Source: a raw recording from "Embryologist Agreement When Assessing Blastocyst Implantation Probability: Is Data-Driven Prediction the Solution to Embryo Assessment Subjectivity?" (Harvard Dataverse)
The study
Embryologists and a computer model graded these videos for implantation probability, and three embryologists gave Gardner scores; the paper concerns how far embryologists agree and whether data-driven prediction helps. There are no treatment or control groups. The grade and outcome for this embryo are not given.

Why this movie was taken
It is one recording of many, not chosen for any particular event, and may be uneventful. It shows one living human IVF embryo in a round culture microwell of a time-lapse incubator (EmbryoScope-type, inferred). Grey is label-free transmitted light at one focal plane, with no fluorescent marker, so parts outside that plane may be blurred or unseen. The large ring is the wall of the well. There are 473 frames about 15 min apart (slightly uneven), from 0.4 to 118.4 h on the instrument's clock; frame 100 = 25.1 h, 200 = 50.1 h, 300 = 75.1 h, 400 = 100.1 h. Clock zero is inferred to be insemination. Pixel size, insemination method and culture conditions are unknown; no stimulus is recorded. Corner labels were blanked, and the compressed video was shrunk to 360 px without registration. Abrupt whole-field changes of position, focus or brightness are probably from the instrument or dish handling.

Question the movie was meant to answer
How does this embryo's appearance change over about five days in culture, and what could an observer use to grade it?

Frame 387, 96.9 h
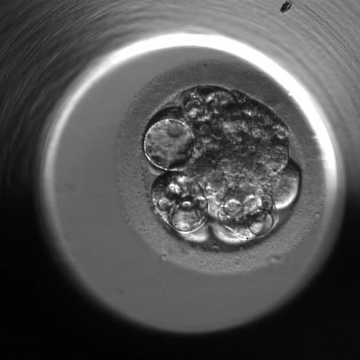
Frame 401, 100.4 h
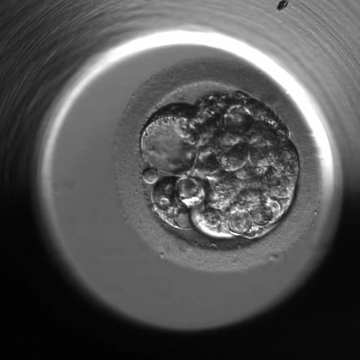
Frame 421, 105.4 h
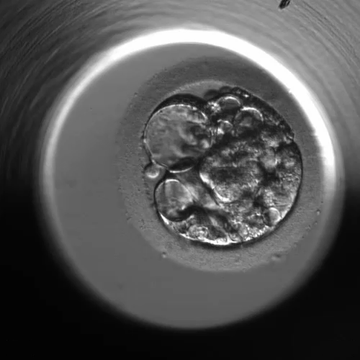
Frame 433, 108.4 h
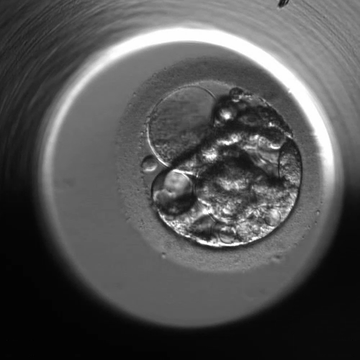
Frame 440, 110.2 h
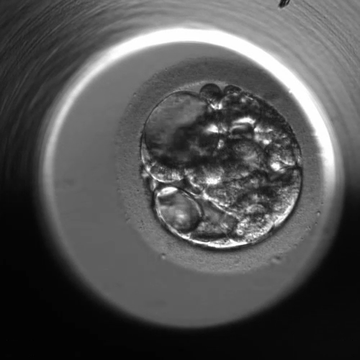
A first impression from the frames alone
A large fluid sphere arises inside an excluded cell and grows until the end. Frames: at 95.2-95.9 h a thin-walled sphere sits inside a coarse cell and pushes its cytoplasm into a crescent. It nearly fills the cell by 96.9 h, and by 118.4 h it is one of the largest compartments in the embryo. Knowledge: late vacuoles are described in human embryos, but simple lysis should end in collapse. Inference: one cell may be acting as its own pump and container, perhaps by moving fluid into an internal apical-like vacuole because it has no sealed neighbours to pump against. A dying cell taking up water, or a small cavity shared by several cells, remains possible.

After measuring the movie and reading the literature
One edge cell fills with a fluid sphere
In one human IVF embryo, an edge cell full of small vacuoles came to hold a single large fluid sphere whose cross-section roughly doubled in 12 hours; the sphere was then abruptly rearranged, and what fills it, and whether the later cavity is the same one, is untested.

First, what could not be shown. One focal plane and no marker mean that single-cell enclosure, pumping, viability and polarity are all untested. The claim that one sphere grows to the end did not hold. The finding is one growing sphere in 1 of 4 embryos viewed.

Origin. A cell beside the fragment mass stays outside the compacted body and is vesiculated by 86-90 h. Larger vacuoles come and go until about 94 h; at 95.2-95.9 h a sharp-walled sphere has a crescent of cytoplasm outside it.

Growth. Between 96 and 108 h the fitted radius rises from 26 to 36.5 px with hand-guided centres (rho 0.96), and from 25 to 35 px with one fixed centre, where scatter is far larger (rho 0.54). The detector scores control sites just as highly, and one of six controls also rises, so the numbers stand only with the outline visible in checks. Independently, the cell's outer edge moves outward while its cap thins. Area therefore about doubles. Slow drift of 4.3 px and frame shifts up to 0.3 px do not change size, and late sharpness is steady. Video compression and shrinking limit small detail, but are unlikely to make a tracked sphere this large; slow rolling of the cell through the plane is not excluded.

Rearrangement. The cap leaves the plane at about 108 h, the boundary deforms inward at 109.2-109.7 h, and a compartment with wall-like lining follows. Its height is 86 px at 111 h, about 100 near 113-115 h and 94-96 after that. It may be the same vacuole or a blastocoel lobe.

Specificity. A second cell of this embryo also held a large vacuole or cavity, gone or merged at about 114 h. Vacuolation is thus not peculiar to one cell, and persistence is not the rule: two cells, two courses.

Explanation. Late vacuolation of a poorly integrated blastomere fits best. Cavitation-type transport is a candidate cause because the timing is compatible (sphere at 95 h, own clear cavity at about 105 h), but swelling of a dying cell or a small cavity between cells fits almost as well.

Literature. The nearest opened paper, PMC8096435, shows single-celled mouse embryos inflating vacuoles with basolateral pumps, so 'own pump and container' is known and the proposed apical identity is unsupported. PMC9627164 shows that vacuolated, uncompacted cells are familiar in human embryos. The record is silent; the source paper was not available. What remains new is one descriptive time course and a late rearrangement.

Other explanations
(a) Degenerating cell taking up water, about 0.35 as driver: for, coarse cell beside fragments, and authors have linked day 3-4 vacuoles to apoptosis or necrosis; against, about 12 h of enlargement without collapse, though slow swelling is not excluded. (b) Small cavity between two or more cells, about 0.25: for, lines and a second outline cross the sphere at frames 381-384, and the late lining looks like outer wall; against, earlier vesicles inside one outline and the crescent. (c) Focus or drift as the cause of the 96-108 h growth, about 0.05: against, small shifts, steady sharpness late in the interval and a container that grows too; one plane cannot exclude slow rolling of the cell, which may explain part of the 430-440 change. (d) Final compartment is a different cavity, e.g. a blastocoel lobe, about 0.45: boundary withdrawal and new lining.

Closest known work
NEAREST: PMC8096435 (opened, passages). Mouse Myh9/Myh10 mutant or fused single-celled embryos form fluid-filled cytoplasmic vacuoles that can reach blastocoel size, carry ATP1A1 and AQP3, and grow at normal rates; fluid accumulation is called cell-autonomous. Same: many vacuoles first, then large fluid vacuoles at the blastocyst stage. Differs: mouse, whole embryos made single-celled, pumps stained; here one cell of one unmanipulated human embryo, no markers. PMC9627164 (opened in parts): 796 of 5,703 human embryos (13.95%) show vacuoles first on days 3-4; vacuolated cells may stay out of compaction; larger vacuoles go with fewer good blastocysts. Same: human, time-lapse, vacuolated uncompacted cells. Differs: no growth course of one vacuole in the parts read. PMC13287814 (opened, passages): V-ATPase-dependent intracellular vacuoles in human blastoids, needed for cavitation; several microns only. PMC9883889 (search result only, not opened): partial compaction and lower blastocyst formation. LEFT AS NEW: a time course of one such vacuole in one human embryo and its late rearrangement; no new mechanism.

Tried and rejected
Seeded circle fit over 376-473: unreliable after frame 432. Unseeded radius with moving centres kept, but the fixed-centre rerun is much weaker (rho 0.54) and six control sites show that the edge score is not specific. Bleb as size control: failed. Instrument jump as cause of the 430-440 change: rejected. My earlier figure of <=0.1 px shift was too tight; the table has 0.2 px at frame 427. My earlier by-eye late growth of 86 to 97 px is replaced by the edge profile, which shows no net growth after about 114 h. Rounded space in OYBM_756 frame 370 as a repeat: an ordinary cavity between cells. Absolute sizes: no pixel size recorded, and two inferred scales disagree.

